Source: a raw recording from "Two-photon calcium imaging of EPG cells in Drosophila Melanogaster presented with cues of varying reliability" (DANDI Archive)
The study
The authors image EPG neurons, the head-direction (compass) cells of the Drosophila central complex, in head-fixed flies walking on an air-supported ball, and ask how cue reliability shapes the head-direction signal and how cues are combined and learned.

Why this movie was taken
It is one of many recordings across flies; nobody chose it for what it shows. Adult female fly 18 (60D05/GCaMP7f) sees a bright stripe in closed loop. Gain is inverted (stripe moves the wrong way when the fly turns) until 19.8 s, the end of an 800 s block, then normal. Cumulative heading was about -173° at 12 s, -49° at 19.5 s, -114° at 30 s and -852° at 58.5 s. GCaMP7f brightens with calcium. The protocerebral bridge, each half of which maps the full circle of directions, runs across the frame. Top: fluorescence, mean of 12 planes. Bottom: rise above each pixel's 20th percentile in this clip, more smoothed; leftover brain movement also shows there. 183 frames, 0 to 59.46 s, about 0.33 s apart, 3 volumes averaged per frame, rigid in-plane motion correction, fixed contrast. No scale; the view is rotated and may be mirrored; the stripe and fly are not shown.

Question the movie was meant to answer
How does EPG activity in the bridge relate to the fly's turning under inverted and normal stripe gain?

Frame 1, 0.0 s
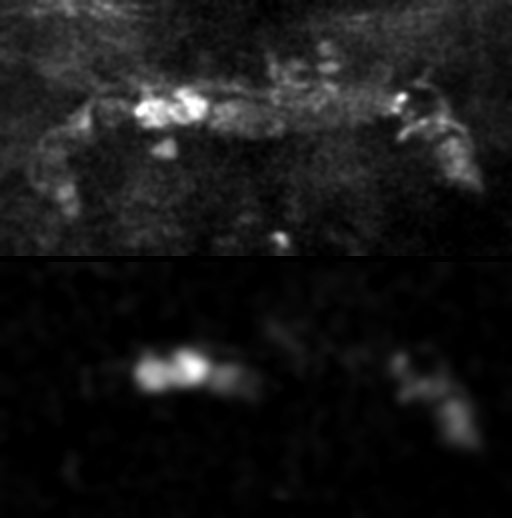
The EPG neurons are the fly's compass cells. From other work, each gathers input in one wedge of the ellipsoid body and sends an axon to one glomerulus of the protocerebral bridge. Recurrent excitation and broad inhibition, partly through Δ7 cells, confine activity to a single bump around the ring, which the bridge displays twice, once per half. PEN neurons push the bump when the fly turns, while ring neurons deliver visual input through plastic inhibitory synapses that can tie it to the stripe. Inverted gain sets these two inputs against each other. After nearly 800 s of conflict, the movie catches its last 20 s and then the return to normal gain, testing which input the bump follows.

The network is now holding a bump. Calcium is high in adjacent glomeruli midway along one half, with a weaker shoulder toward the midline, while a dimmer active patch occupies the outer part of the other half. Two separated peaks fit the bridge's duplicated map of one heading. The difference in brightness could reflect uneven expression, imaging depth or real asymmetry between the halves. Several faint processes and spots show little or no rise, so they are probably mostly baseline fluorescence. One frame cannot show whether this bump follows stripe or self-motion.

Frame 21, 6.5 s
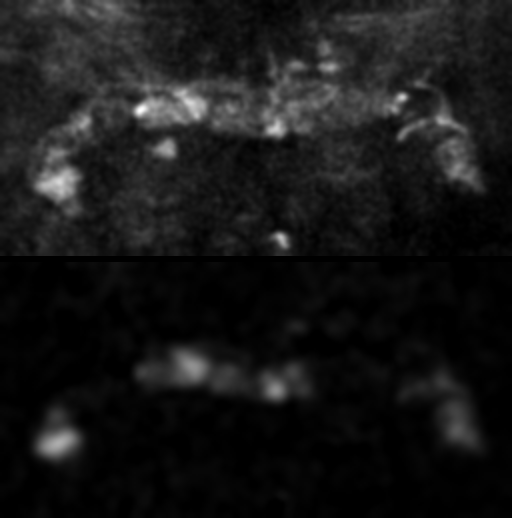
The compass has abruptly re-represented heading. For about 5.6 s the network held one bump that wandered by roughly one glomerulus: activity first leaned toward the midline in the brighter half and toward the outer end in the other, then both peaks drifted back. Moving the same way along the bridge together, they support a duplicated map of one heading.

Within about a second, the old glomeruli dimmed while new calcium rose at the outer end of the formerly brighter half and beside the midline. These new peaks are about half a bridge apart, as expected for one displaced bump shown twice. They lie only two to three glomeruli beyond the old ones in heading space, nominally 90 to 135°. The glomeruli between old peak and midline are also active, which hints at a fast sweep, but a jump is not excluded. The old peaks probably persist as slowly clearing calcium and through averaging, though two briefly competing bumps are possible.

The fly turned about 75° in the negative direction between 3 and 6 s while the bump barely moved, so this may be a late catch-up. Under closed loop that turn also moved the stripe, so PEN drive and a visually driven reset remain indistinguishable.

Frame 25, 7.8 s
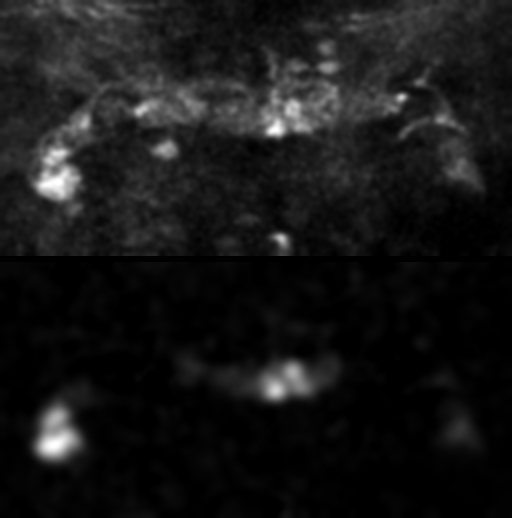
The compass settles on its new heading, though not in one clean step. EPG calcium at the outer end of the formerly brighter half and around the midline first strengthens, then weakens by 7.5 s while the old mid-half glomeruli and the opposite outer end stay active or partly recover. By 7.8 s the new pair clearly dominates and the old peaks are nearly gone.

The partial recovery is small and could include axial brain movement, but it weakens my suggestion that the old peaks were only clearing calcium. The bump may have wavered, or two positions may have competed until recurrent excitation and shared inhibition favoured one.

The winning activity also spreads into the next glomerulus inward from the outer end and, past the midline, toward the other half. Both copies thus lean the same way along the bridge, continuing the earlier direction. PEN drive during a turn could do this, but so could a shift in visual input.

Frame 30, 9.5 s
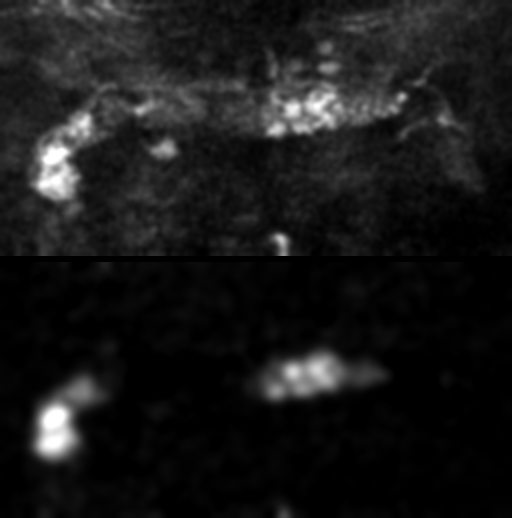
The bump is now moving rather than settling: after holding until about 8.2 s, it advances by about one glomerulus in roughly a second. Calcium in the outer half that won the earlier shift spreads inward from its end, while the midline activity moves into the other half and reaches further outward by 9.5 s. The two copies again move together along the bridge, as expected if neighbouring EPG neurons are recruited ahead of the bump while inhibition silences those behind.

The dim outer patch of the other half disappears by about 8.8 s. Because each half maps a full circle, its outer end adjoins the midline in heading space, so that patch could have been the bump's trailing flank. This makes a single bump crossing the map's seam more likely than the two competing positions I suggested, and favours a fast sweep.

Steady drift suits PEN drive during a turn, but a moving stripe could do the same.

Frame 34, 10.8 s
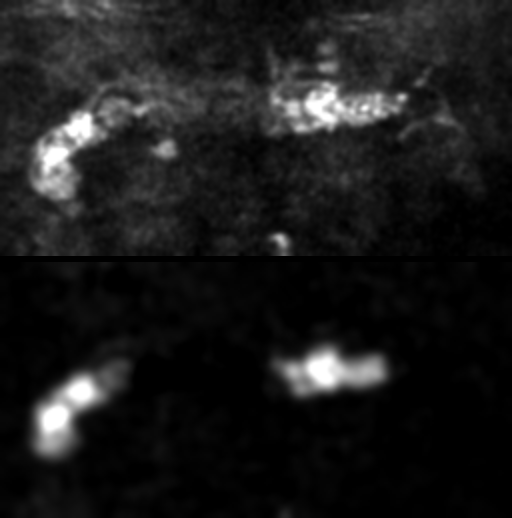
The bump keeps travelling in the same direction, but unevenly. The EPG population recruits the next glomeruli slightly by 9.8 s, nearly holds until 10.5 s, then makes most of its advance by 10.8 s. In the half active at its outer end, the outermost glomerulus dims, the third one in brightens strongly, and calcium begins to rise just beyond it. In the other half, activity fades beside the midline and strengthens outward.

Matching gains ahead and losses behind in both copies indicate a shift of one bump by roughly a glomerulus, about 40° of heading, rather than a general rise in excitability. Resting processes stay in place, so in-plane brain movement cannot explain it. The trailing neurons dim within about a third of a second, which suggests that their firing dropped quickly, probably through shared inhibition, with residual calcium still widening the bump.

The fly is turning slowly in the negative direction, by about 20° between 9 and 10.5 s, so the bump moves in a direction that can serve as a reference for later turns, but further than the turn itself. PEN drive could supply the direction; under inverted gain the stripe moves too, so a visual contribution remains possible.

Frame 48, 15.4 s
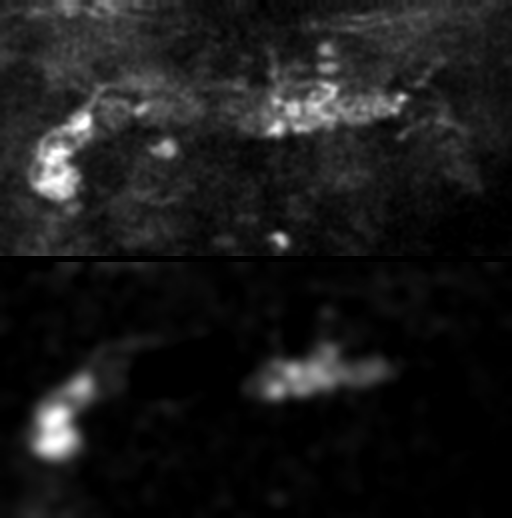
The compass overshoots slightly, then turns back. Until about 12.4 s the EPG bump completes its earlier advance: the outermost glomerulus of one half dims further, while activity in the other half strengthens away from the midline. By 13.1 s both trends have reversed. Calcium returns slowly to the outermost glomerulus and toward the midline, then shifts faster between 14.7 and 15.4 s, about one glomerulus in all. Both copies retrace their path together, so one bump is moving back.

The fly's heading reverses at about 12 s and has gained about 100° by 15 s, so the bump reversal accompanies a real turn, probably with oppositely biased PEN drive. The bump retraces only about 35° by 15 s, so it follows late or incompletely, perhaps because the inverted stripe opposes the self-motion signal. The stripe also reverses whenever the fly does, so direction alone cannot identify the driver; comparing bump direction per turn after 19.8 s could.

The midline copy also becomes dimmer and broader at 15.4 s, while the other stays bright. Averaging across a moving bump could contribute, but fine processes also change appearance, so axial brain movement may explain this asymmetry.

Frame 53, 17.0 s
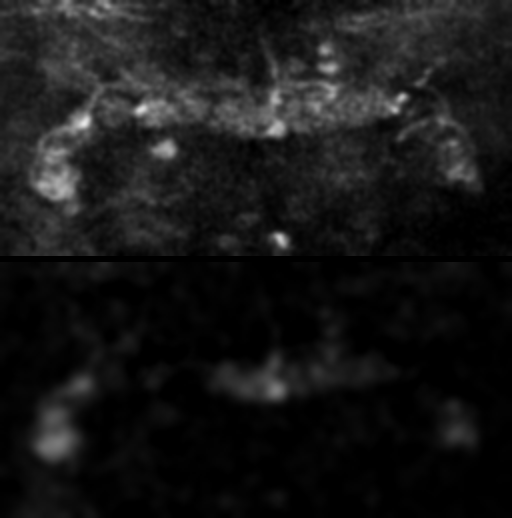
The bump keeps moving back and becomes weaker and broader as it reaches the map's seam. Both EPG copies stay strong until about 16.0 s, then lose calcium from 16.3 s onward, with the peak falling to less than half by 17.0 s. By then the third and second glomeruli from the outer end of one half have faded, and the end itself has also dimmed. Around the midline, activity spreads into that same half, while a new patch grows at the other half's outer end from 16.3 s. These matching shifts fit one bump wrapping around in each half and support the earlier seam interpretation.

Resting spots stay bright, so signal loss cannot explain the decline. Lingering calcium could lower and widen the bump, but falling excitation is also likely, because the fly's positive turn has slowed to 10 to 20° per second. The bump nevertheless moves about 50° between 15.4 and 17.0 s, partly catching up with the earlier turn. In other recordings, less walking or less reliable cues can weaken the bump; conflicting visual and PEN input might do so here, but neither walking speed nor stripe position is shown.

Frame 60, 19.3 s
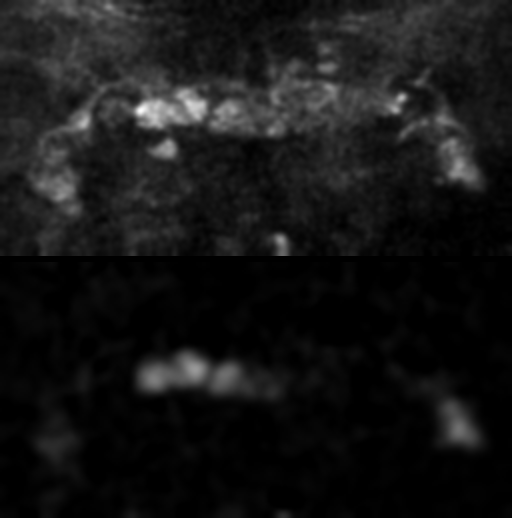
The compass completes its wrap around the map and re-forms a strong bump near where it began. By 17.6 s EPG calcium has moved from the midline into the adjoining glomeruli of one half and risen at the other half's outer end. By 18.3 s the mid-half glomeruli dominate, while the old outer-end activity has faded. These linked shifts again suggest one bump passing the seam.

The handover then briefly falters: at 18.6 s the old outer end and midline partly recover alongside the new peaks, before fading by 19.3 s. The bump may waver, or two positions may compete briefly, though axial movement could contribute. Partial recovery of the peak suggests the earlier weakening was temporary, with recurrent excitation probably rebuilding the new peak while shared inhibition suppresses the old.

The whole reversal since about 12 s spans nearly four glomeruli, about 170°, against a positive turn of about 140° by 18 s. Most of the turn came before 15 s and most of the bump's travel after it, so the compass ends with roughly the right displacement but arrives late. The direction becomes a reference for turns after 19.8 s, but does not yet separate PEN drive from stripe input.

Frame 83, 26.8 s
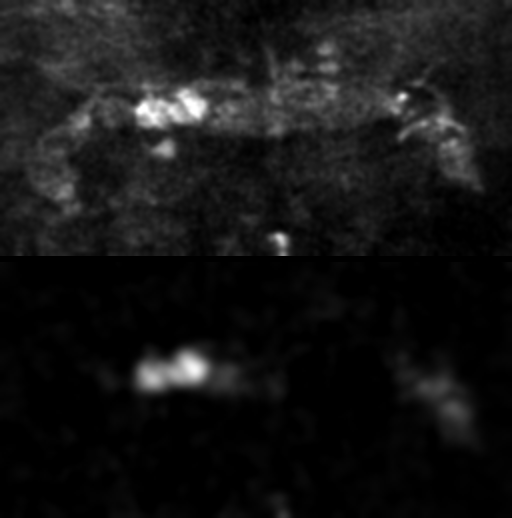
The compass keeps the same general heading across the switch to normal gain, with no abrupt reset. This is unsurprising: the switch changes how the stripe will follow future turns, but need not move the stripe itself.

By 20.6 s the EPG bump leans slightly toward the midline in the brighter half, where the outermost active glomerulus dims. Activity spreads further toward the midline at 24.2 s. It then shifts back: by 25.5 s the midline side fades and the outer glomerulus recovers, and by 26.8 s two mid-half glomeruli are bright and compact. The other copy moves inward from its outer end, so one bump has shifted back by about a glomerulus, nearly 50°.

Stronger local excitation and inhibition of the flanks may sharpen the bump. The fly's turning does not account for this path. Between 21 and 24 s it turns about 67° in the negative direction, yet the bump advances only slightly; between 24 and 27 s it turns back by only about 12° while the bump slips back several times further. The compass therefore loses ground against self-motion soon after the switch. A visual map learned under inversion could pull it this way, but ordinary drift is also possible.

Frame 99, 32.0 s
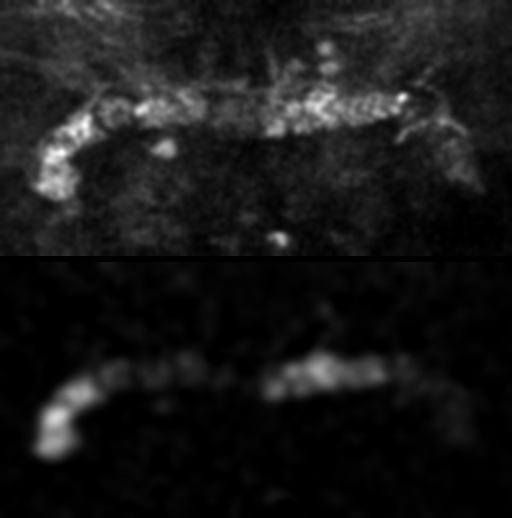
The compass leans and returns around one heading, then swings to a very different one in about a second. Between 28 and 29 s both EPG copies move onward by nearly a glomerulus, weakening and spreading enough to light the seam, then return by 29.4 s. The fly turns about 50° negative and then 37° positive at the same time, so this lean is probably a faithful update. Otherwise the same two mid-half glomeruli stay active until 31.0 s, as recurrent excitation and inhibition would maintain.

By 32.0 s these EPG neurons have dimmed to a remnant. Calcium has risen in the three outermost glomeruli of that half and from the midline well into the other. Both copies move nearly four glomeruli, about 170°. At 31.4 to 31.7 s activity rises at the midline and the outer end while the fourth glomerulus stays dim, which supports onward travel through the map's seam, although a jump in that direction remains possible. The bump's breadth could reflect fast motion, averaging and residual calcium.

The fly turns about 133° negative between 30 and 31.5 s and about 40° more by 33 s, matching the bump's size and direction, with the bump somewhat late. Negative turns thus move the bump the same way as under inverted gain, as PEN drive predicts. Under normal gain the stripe would now push it that way too.

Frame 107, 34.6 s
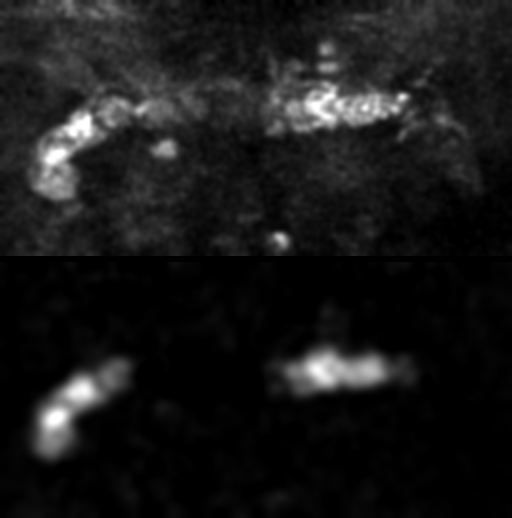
The compass consolidates its new heading, then creeps onward by about half a glomerulus. From 32.0 to 33.7 s the three outermost glomeruli of one half and the midline side of the other stay active while the old mid-half remnant disappears. By 34.3 to 34.6 s the outermost glomerulus has dimmed and the fourth one in has joined; in the other half, calcium falls beside the midline and grows outward. Both copies lean the same way, so one bump is moving slowly, becoming brighter and better confined as recurrent excitation and inhibition probably rebuild it.

The remnant faded, returned faintly around 33 s, then vanished, while fine processes changed with it, so axial movement may explain part of the breadth I attributed to fast motion at 32.0 s.

This drift is opposite to the reversal during the positive turn under inverted gain. The fly is turning slowly in the negative direction, by roughly 35° over this stretch, close to the bump's 25 to 30°. The bump's direction per turn is therefore unchanged across the gain switch, which favours PEN drive over a bump locked to the stripe by one fixed map.

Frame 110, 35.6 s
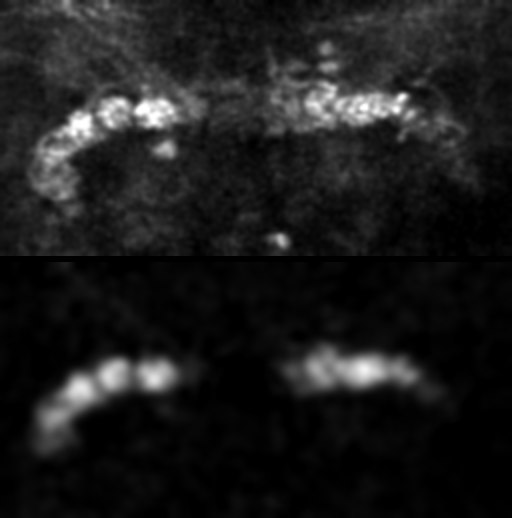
The compass speeds up its onward sweep, moving the bump by a little over one glomerulus in a second, though not smoothly. In the half active near its outer end, EPG neurons of the fifth glomerulus inward gain calcium at 35.0 s as the second dims. At 35.3 s this partly reverses, then by 35.6 s the fourth and fifth brighten strongly while the second and third fade. The other copy loses activity on its midline side and extends outward, so one bump is advancing. Its wide, flatter profile probably combines motion, averaging and residual calcium. The brief setback is small and could be a wavering turn or axial movement.

The fly is turning in the negative direction, at about 24° per second, while the bump moves at about 50° per second. The direction again opposes that seen during the earlier positive turn, as PEN drive predicts. A stripe-locked bump would instead have moved the same way in both cases, since the gain and the turn had both flipped. The extra speed may be catching up after the bump lagged the fly's large turn since 30 s.

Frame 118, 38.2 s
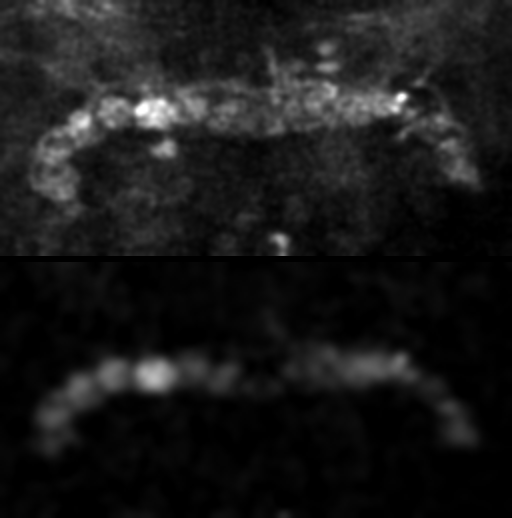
The compass falters, recovers, then loses focus. By 36.6 s the EPG bump has slipped back by roughly two-thirds of a glomerulus. In the half active near its outer end, calcium concentrates in the second and third glomeruli while the fifth dims, and the other copy tightens toward the midline. By 37.2 s the bump has re-advanced by just over a glomerulus, with the fifth brightest. Both copies move together, so the heading estimate really shifts; the sweep I described at 35.6 s was less continuous than it seemed. The fly keeps turning in the negative direction across the retreat, with no counter-turn in the heading samples, so a visual correction or instability of the bump is more likely than self-motion drive, unless a very brief counter-turn fell between samples.

From 37.9 s the peaks fall while weak activity spreads inward to the sixth and seventh glomeruli and to the other half's outer end, the next positions in the advance. By 38.2 s much of the bridge is faintly active, still peaking at the fifth. The fly has entered a fast negative turn, nearly 80° per second, so a moving bump blurred by averaging and slow calcium decay probably explains much of this, though weaker excitation or inhibition may add to it. Persistently bright resting spots argue against general signal loss.

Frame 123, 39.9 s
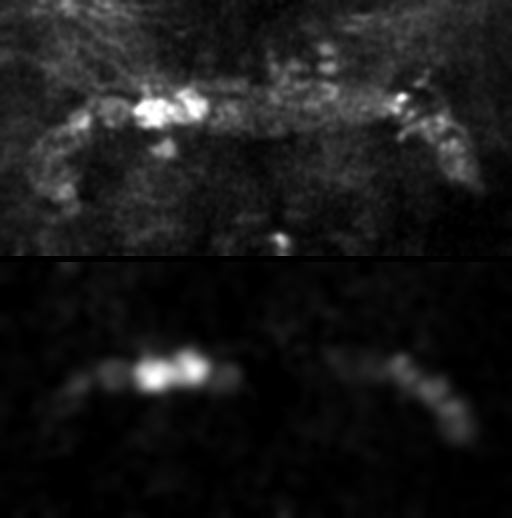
The compass regains focus about half a glomerulus onward as the fly stops turning. By 38.6 s the EPG neurons of the sixth glomerulus have brightened beside the fifth, and the peak then stays put. Weak activity elsewhere lingers, flickering, until about 39.2 s. By 39.9 s it has largely faded while the fifth and sixth brighten, and the other half's activity has retreated from the midline side to the outer glomeruli. Gain at the peak with loss at the flanks suggests recurrent excitation and shared inhibition strengthening one bump.

The broad, weak activity coincides with the fly's fast turn, about −117° between 37.5 and 39 s, and focus returns when turning nearly stops. Rapid rotation with averaging and lingering calcium therefore remains a good explanation. Yet the bump has moved only about 60° since 37.2 s, half of the turn, so a weak or poorly confined bump may also have failed to integrate all of it.

The bump is back near its position before 31 s. If it travelled onward throughout, it has gone almost once around, close to the fly's net turn of about −375° since 30 s.

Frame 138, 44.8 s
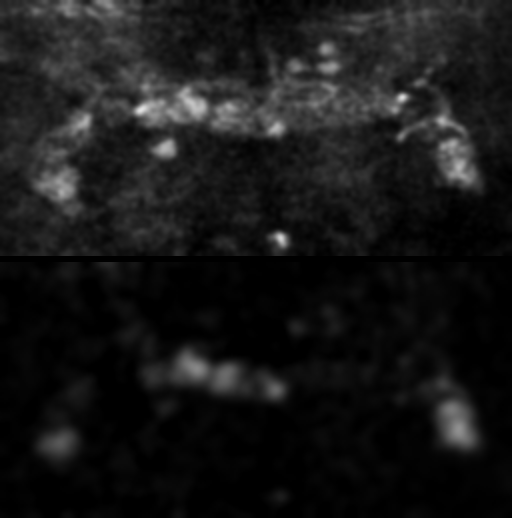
The compass holds, leans onward, then starts to cross the map's seam again. Until about 41.5 s the fifth and sixth glomeruli stay the focus, apart from a brief flicker, while the fly barely turns. By 43.1 s EPG calcium has fallen in the fifth and risen in the seventh, while the other half's activity has withdrawn to its outer end: one bump has moved about half a glomerulus. It pauses there until 43.8 s, then by 44.8 s the fifth and sixth dim, the midline end brightens, and the same half's outermost glomerulus lights up, as expected if the bump wraps.

The lower, wider profile resembles the earlier seam crossing and probably combines motion, averaging and lingering calcium, though weaker excitation or axial movement could add to it.

The fly turns about 56° in the negative direction between 42 and 43.5 s, then begins a faster turn at about 70° per second. The bump advances in the same sense at both stages, opposite to its shift during the positive turn under inverted gain, which again favours PEN drive over one fixed stripe map. It initially covers less than the turn and then speeds up, so it seems to lag.

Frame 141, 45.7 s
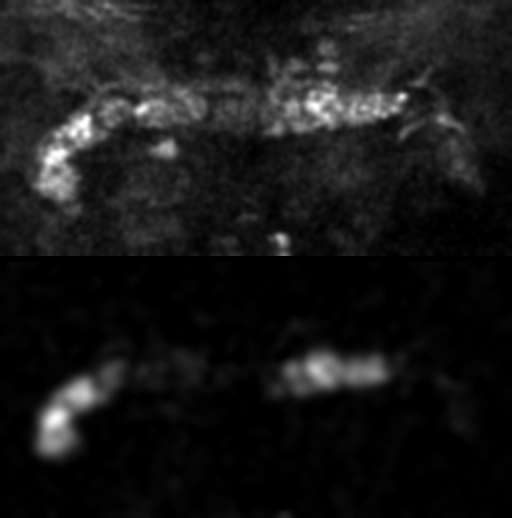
The compass completes its seam crossing, but the network loses focus before settling. At 45.1 and 45.4 s EPG calcium rises at the outer end of one half and weakly along the other, while the old fifth to seventh glomeruli persist and the fifth even recovers slightly. By 45.7 s the old peaks and the other half's outer patch have nearly gone. The three outermost glomeruli, led by the second and third, are now bright, as is the stretch from the midline into the other half.

Since 44 s both copies have moved about four glomeruli, mostly in the last third of a second. Lingering calcium and averaging probably contribute, but recovery behind the bump suggests brief competition or weak inhibition, resolved when shared inhibition let one peak win. A jump remains possible.

Seam activity preceding the new peaks favours onward travel, and so does the fly: it turns about 147° in the negative direction between 43.5 and 46.5 s, close to the bump's 180°. The bump is back near its 32 s position after roughly one circuit if its path was continuous, and the fly has turned about 400° in that time. Size and direction both fit PEN drive, with the stripe now pushing the same way.

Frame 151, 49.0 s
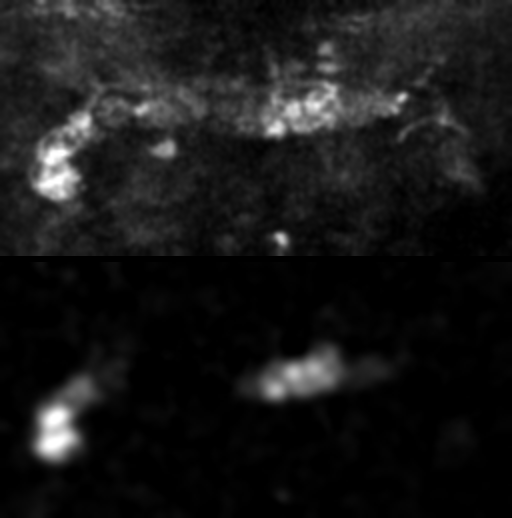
The compass consolidates after the seam crossing, then slips back toward it. Until about 46.7 s the EPG peaks strengthen with little movement, as expected when recurrent excitation rebuilds a bump and inhibition clears its old position. The bump then mostly holds through 48.4 s, while calcium in the outermost glomerulus of one half creeps up. By 49.0 s the two outermost glomeruli dominate and the third has dimmed; in the other half, the outward stretch fades and activity shifts toward the midline. Both copies retreat together by about half to one glomerulus, mostly in the last two-thirds of a second.

The fly is not turning back. Its heading moves another 50° negative between 46.5 and 48 s while the bump holds, then about 18° more by 49.5 s, so the bump stalls and then retreats against the turn. PEN drive does not predict this; a visual correction, drift toward a favoured position or a brief unsampled counter-turn could. The midline copy is also dimmer, perhaps partly from axial movement. If both seam crossings ran onward, the bump had covered roughly one and a half circuits since 30 s before this retreat, slightly less than the fly's 620°.

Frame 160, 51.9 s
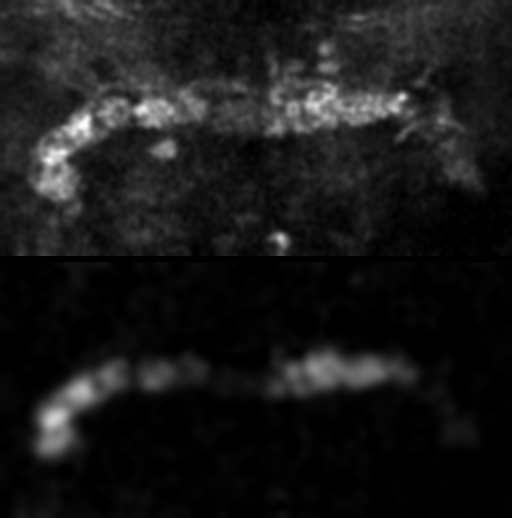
The compass loses focus, rebuilds, then starts onward again. From 49.7 to 50.3 s the EPG peaks fall to a weak, wide profile. Calcium appears faintly in the fourth and fifth glomeruli of one half, while the midline copy leans into that half and the other half's outer end brightens. The latter two changes continue the retreat toward the seam. Activity on both flanks argues against a simple fast turn, and the fly is turning only moderately, about 46° positive between 49.5 and 51 s; weaker recurrent excitation or inhibition is likelier, perhaps with averaging and some axial movement, since resting spots persist. The retreat during this stretch does have the direction PEN drive predicts for a positive turn.

The bump does not cross. By 51.6 s the flanks are silent, the second glomerulus leads and the other half's activity has left the midline and extended outward, so shared inhibition has probably restored one peak about a glomerulus onward.

By 51.9 s the outermost glomerulus dims as the fourth to sixth brighten, and the other copy spreads outward. This asymmetric widening suggests renewed advance. The fly has by now reversed into a negative turn of about 50° per second, so the bump's retreat and advance follow the fly's own reversal.

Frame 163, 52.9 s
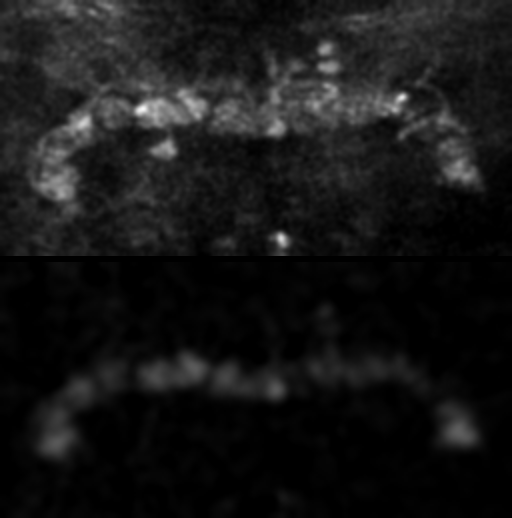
The compass resumes its onward sweep, fast, carrying the bump about four glomeruli toward the map's seam. Until 52.3 s the advance is slight, with the second and third glomeruli of one half still leading. By 52.6 s these EPG neurons have dimmed and the fifth and sixth lead. By 52.9 s the sixth is the peak, calcium has spread into the seventh and to the midline, and the other half's middle has faded while its outer end lights up. Both copies shift together, and the succession through the fifth to seventh supports travel along the ring, although the fourth never led and old and new positions coexist at 52.6 s, so a skip is possible.

The peaks fall by roughly half, probably from speed, averaging and lingering calcium. The outermost glomerulus stays active as the midline rises, as expected near the seam.

The fly turns about 73° in the negative direction between 51 and 52.5 s, then almost stops. The bump moves in the right direction, but nearly 200° in two-thirds of a second, far more than this turn. It had lagged the fly's accumulated rotation, so the step may be a correction, visual or internal. If all crossings ran onward, the bump has covered a little over two circuits since 31 s, against about 665° of turning since 30 s. Under normal gain a stripe-locked bump would agree in direction too.

